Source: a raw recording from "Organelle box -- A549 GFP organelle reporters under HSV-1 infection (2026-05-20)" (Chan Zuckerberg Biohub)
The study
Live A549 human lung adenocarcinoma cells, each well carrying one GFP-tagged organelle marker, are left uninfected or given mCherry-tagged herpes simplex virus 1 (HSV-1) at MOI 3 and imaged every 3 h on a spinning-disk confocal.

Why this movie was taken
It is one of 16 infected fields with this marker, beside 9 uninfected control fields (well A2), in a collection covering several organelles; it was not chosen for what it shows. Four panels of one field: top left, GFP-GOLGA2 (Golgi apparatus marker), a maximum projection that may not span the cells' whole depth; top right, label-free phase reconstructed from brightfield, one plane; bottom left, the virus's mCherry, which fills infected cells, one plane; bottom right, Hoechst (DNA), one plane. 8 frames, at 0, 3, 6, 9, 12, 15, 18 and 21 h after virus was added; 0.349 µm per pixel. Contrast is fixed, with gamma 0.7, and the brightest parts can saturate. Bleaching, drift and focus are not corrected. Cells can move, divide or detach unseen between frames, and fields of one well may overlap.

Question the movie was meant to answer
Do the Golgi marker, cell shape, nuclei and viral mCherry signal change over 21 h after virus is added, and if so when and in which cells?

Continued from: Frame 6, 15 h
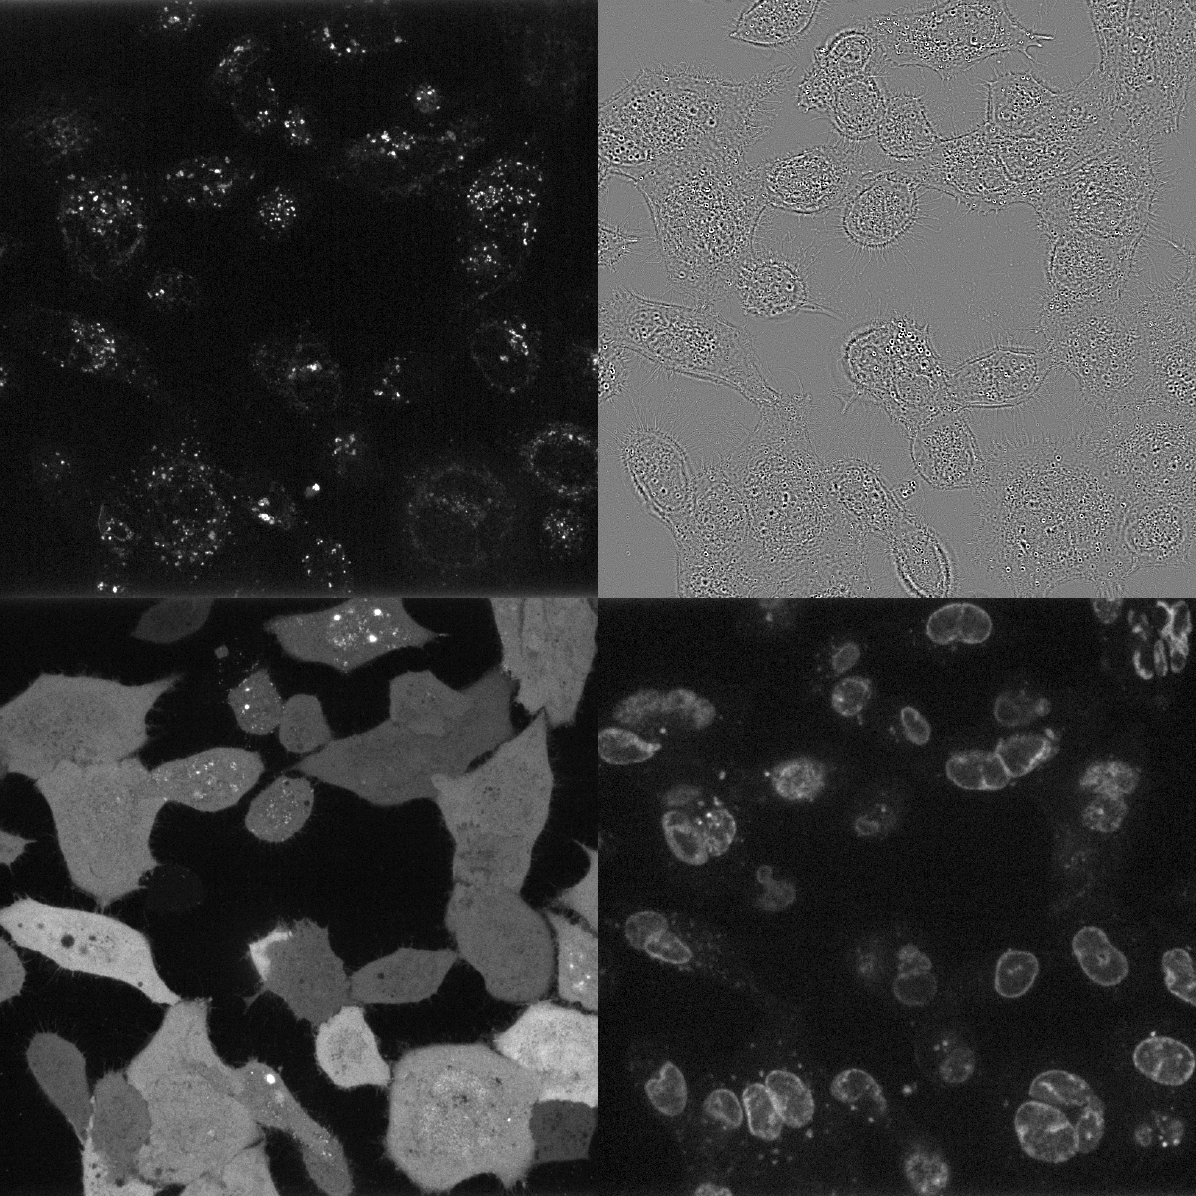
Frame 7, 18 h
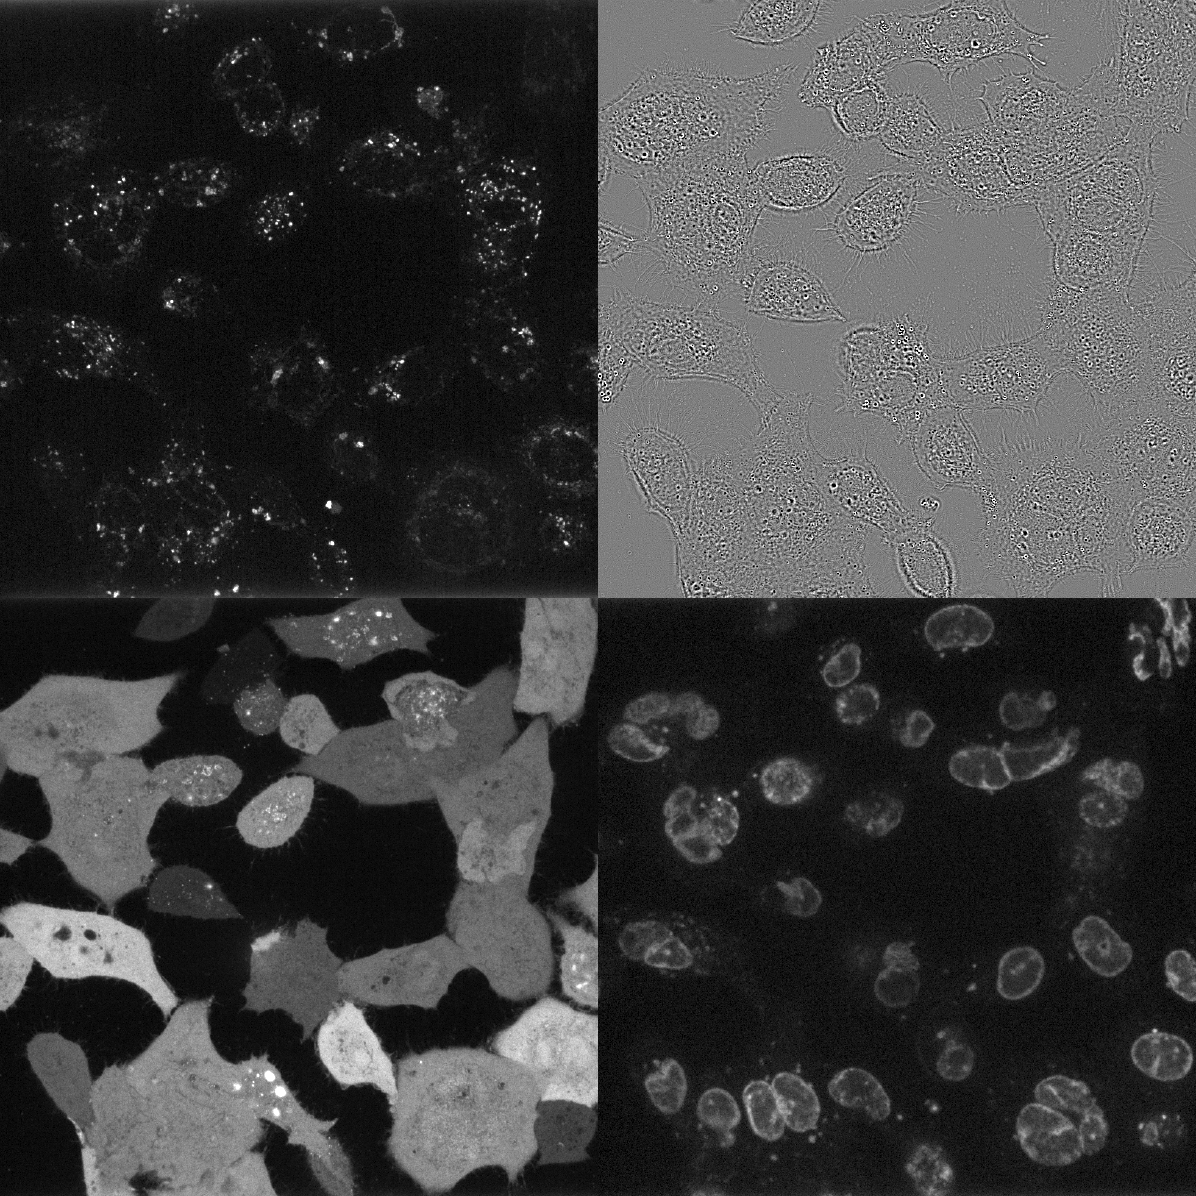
The last lagging cells have begun expressing viral genes, and most of the sheet remains attached with no widespread lysis. The left-centre cell that held only a trace has respread into a teardrop with weak mCherry and puncta, and the small cell near the top is now faintly positive.

The inset in the tall right-hand cell is now brighter than its surroundings, with sharp jagged edges. It is therefore probably a separate overlapping cell that caught up and then overtook its neighbour, which shows that matching mCherry alone cannot prove fusion. The same caution applies at the lower left, where a late cell has nearly matched its bright neighbour and the border between them has faded.

Golgi remnants keep rearranging. In the late upper-centre cell, the fragments seen at 12 and 15 h now lie more along its nuclei. Rings are clearer in the top cell and the upper pair, but the right-side cell's partial ring has broken up, so perinuclear GOLGA2 is not a fixed endpoint.

mCherry aggregates multiply in the lower-centre cell and appear in the upper-right cell. Rounded mCherry-excluding areas enlarge in the bright left cell, the largest from about 5 to 6 µm, probably vacuoles formed by disturbed endosomal traffic.

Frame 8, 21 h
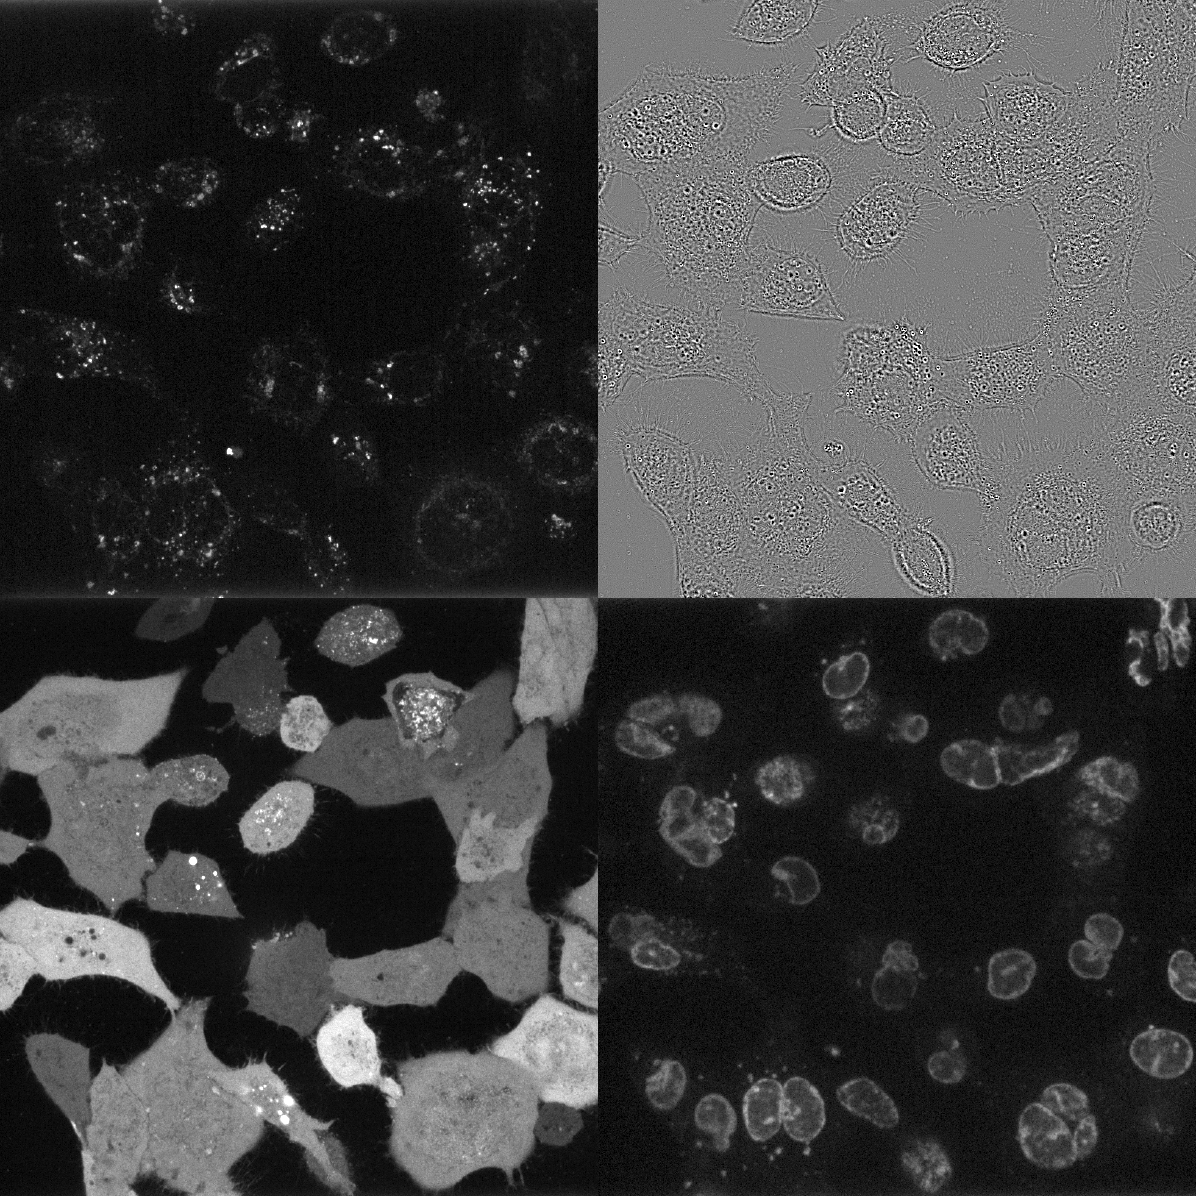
A few late-infected cells are contracting individually, while most stay attached. The top cell has contracted from angular to oval, and the small cell at the lower-right corner has rounded to about half its spread area with much fainter Hoechst. Its mCherry is as concentrated as before, so it has not visibly leaked its cytoplasm; it may be dying or simply detaching, and the nucleus may have left the focal plane.

The teardrop cell near the left-centre keeps spreading as mCherry rises and gathers into large round bodies. Its GOLGA2 is brighter again but lies in several puncta grouped to one side, not in the single compact cluster it had until 6 h. That cluster was lost before its mCherry was detectable, so Golgi breakup came first here. Rings persist around the multinucleate lower-right body and the lower-left paired nuclei.

In the upper pair, mCherry now looks nearly continuous. Fusion is possible, but the rounded partner keeps its outline in phase and its nucleus has blurred, so it may only have left the mCherry plane. The dark cleft around the upper-right cell's aggregate-filled body, already starting at 18 h, is now complete and probably reflects shrinkage.

The bright left cell's vacuoles are smaller again, the largest now about 4 µm, so the enlargement noted at 18 h was not sustained.

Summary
HSV-1 expresses its genes and replicates in the nucleus, then uses the host's Golgi and endosomal membranes to mature its glycoproteins and envelope its capsids. At 0 h these A549 cells formed a nearly confluent sheet, with mostly compact GOLGA2 clusters beside textured nuclei. By 3 h many had contracted, when only one cell showed faint mCherry. Expression spread asynchronously, from about a third of the cell area at 6 h to nearly every cell by 12 h and the last laggards by 18 h. Late onset fits either slow primary infection or spread from neighbours.

Golgi ribbons broke up over the same period, mostly in expressing cells but in some before mCherry was detectable, and almost no large clusters remained by 12 h. Perinuclear rings appeared from 6 h in one bright cell and later in others. From 6 h, and more widely from 9 h, Hoechst moved to nuclear rims and strands, consistent with replication compartments displacing host chromatin. Some contracted cells had respread by 12 h, and mCherry aggregates accumulated in several. At 21 h a few cells were contracting, but most remained attached, so this field showed no widespread lysis.

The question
Yes, all four features change, and three uninfected fields show none of these changes. There the sheets stay flat and close their gaps, about nine tenths of bright GOLGA2 stays in large clusters, and nuclear texture is stable. mCherry is faint in one cell at 3 h, in a subset at 6 h and nearly everywhere by 12 h. Golgi breakup at 6 h is strongest in mCherry-positive cells, as in two other infected fields. Yet it does not follow the reporter in every cell: the left-edge cell had scattered by 3 h and the later teardrop cell by 9 h, both before clear mCherry, whereas the upper-centre cell kept a compact cluster until its mCherry first appeared. Invisible early infection probably explains this, since reporter takes time to accumulate, but contraction could contribute. Other work places Golgi fragmentation late in infection [PMC7948757]. Bright GOLGA2 falls by about two thirds here but is steady or rises in controls, so bleaching is not the main cause. Hoechst dims in controls too, so its overall dimming is partly not viral; its redistribution is seen only in infected cells. Early rounding is specific to infected fields, but virus and inoculum cannot be separated.

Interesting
First, GOLGA2 rings some nuclei. This could be Golgi remnants gathering there or GOLGA2 moving onto nuclear-envelope or ER membrane. Confidence is moderate that rings of puncta form, but low on mechanism, because uninfected cells with diffuse GFP also show a nuclear rim and the lower-right body includes such a cell. Co-imaging lamin, an ER marker and a second Golgi protein would test it.

Second, three bodies at the lower right became one with three clustered nuclei and even mCherry by 9 h, whereas other touching cells kept sharp borders. Selective fusion is likely there. Two of its nuclei probably came from a division between 3 and 6 h, so sister cells may have rejoined. Overlap can mimic fusion, as the inset that matched and then outshone its neighbour showed. Mixing differently labelled cells, with and without a gB-deficient virus, would test it.

Third, mCherry aggregates enlarge in some cells while others stay smooth. They could be lysosomal deposits or viral protein assemblies. The accumulation is certain; its identity is not. Lysosome staining, capsid staining and correlative electron microscopy would distinguish these, and an mCherry-only control would test for a tag artefact.

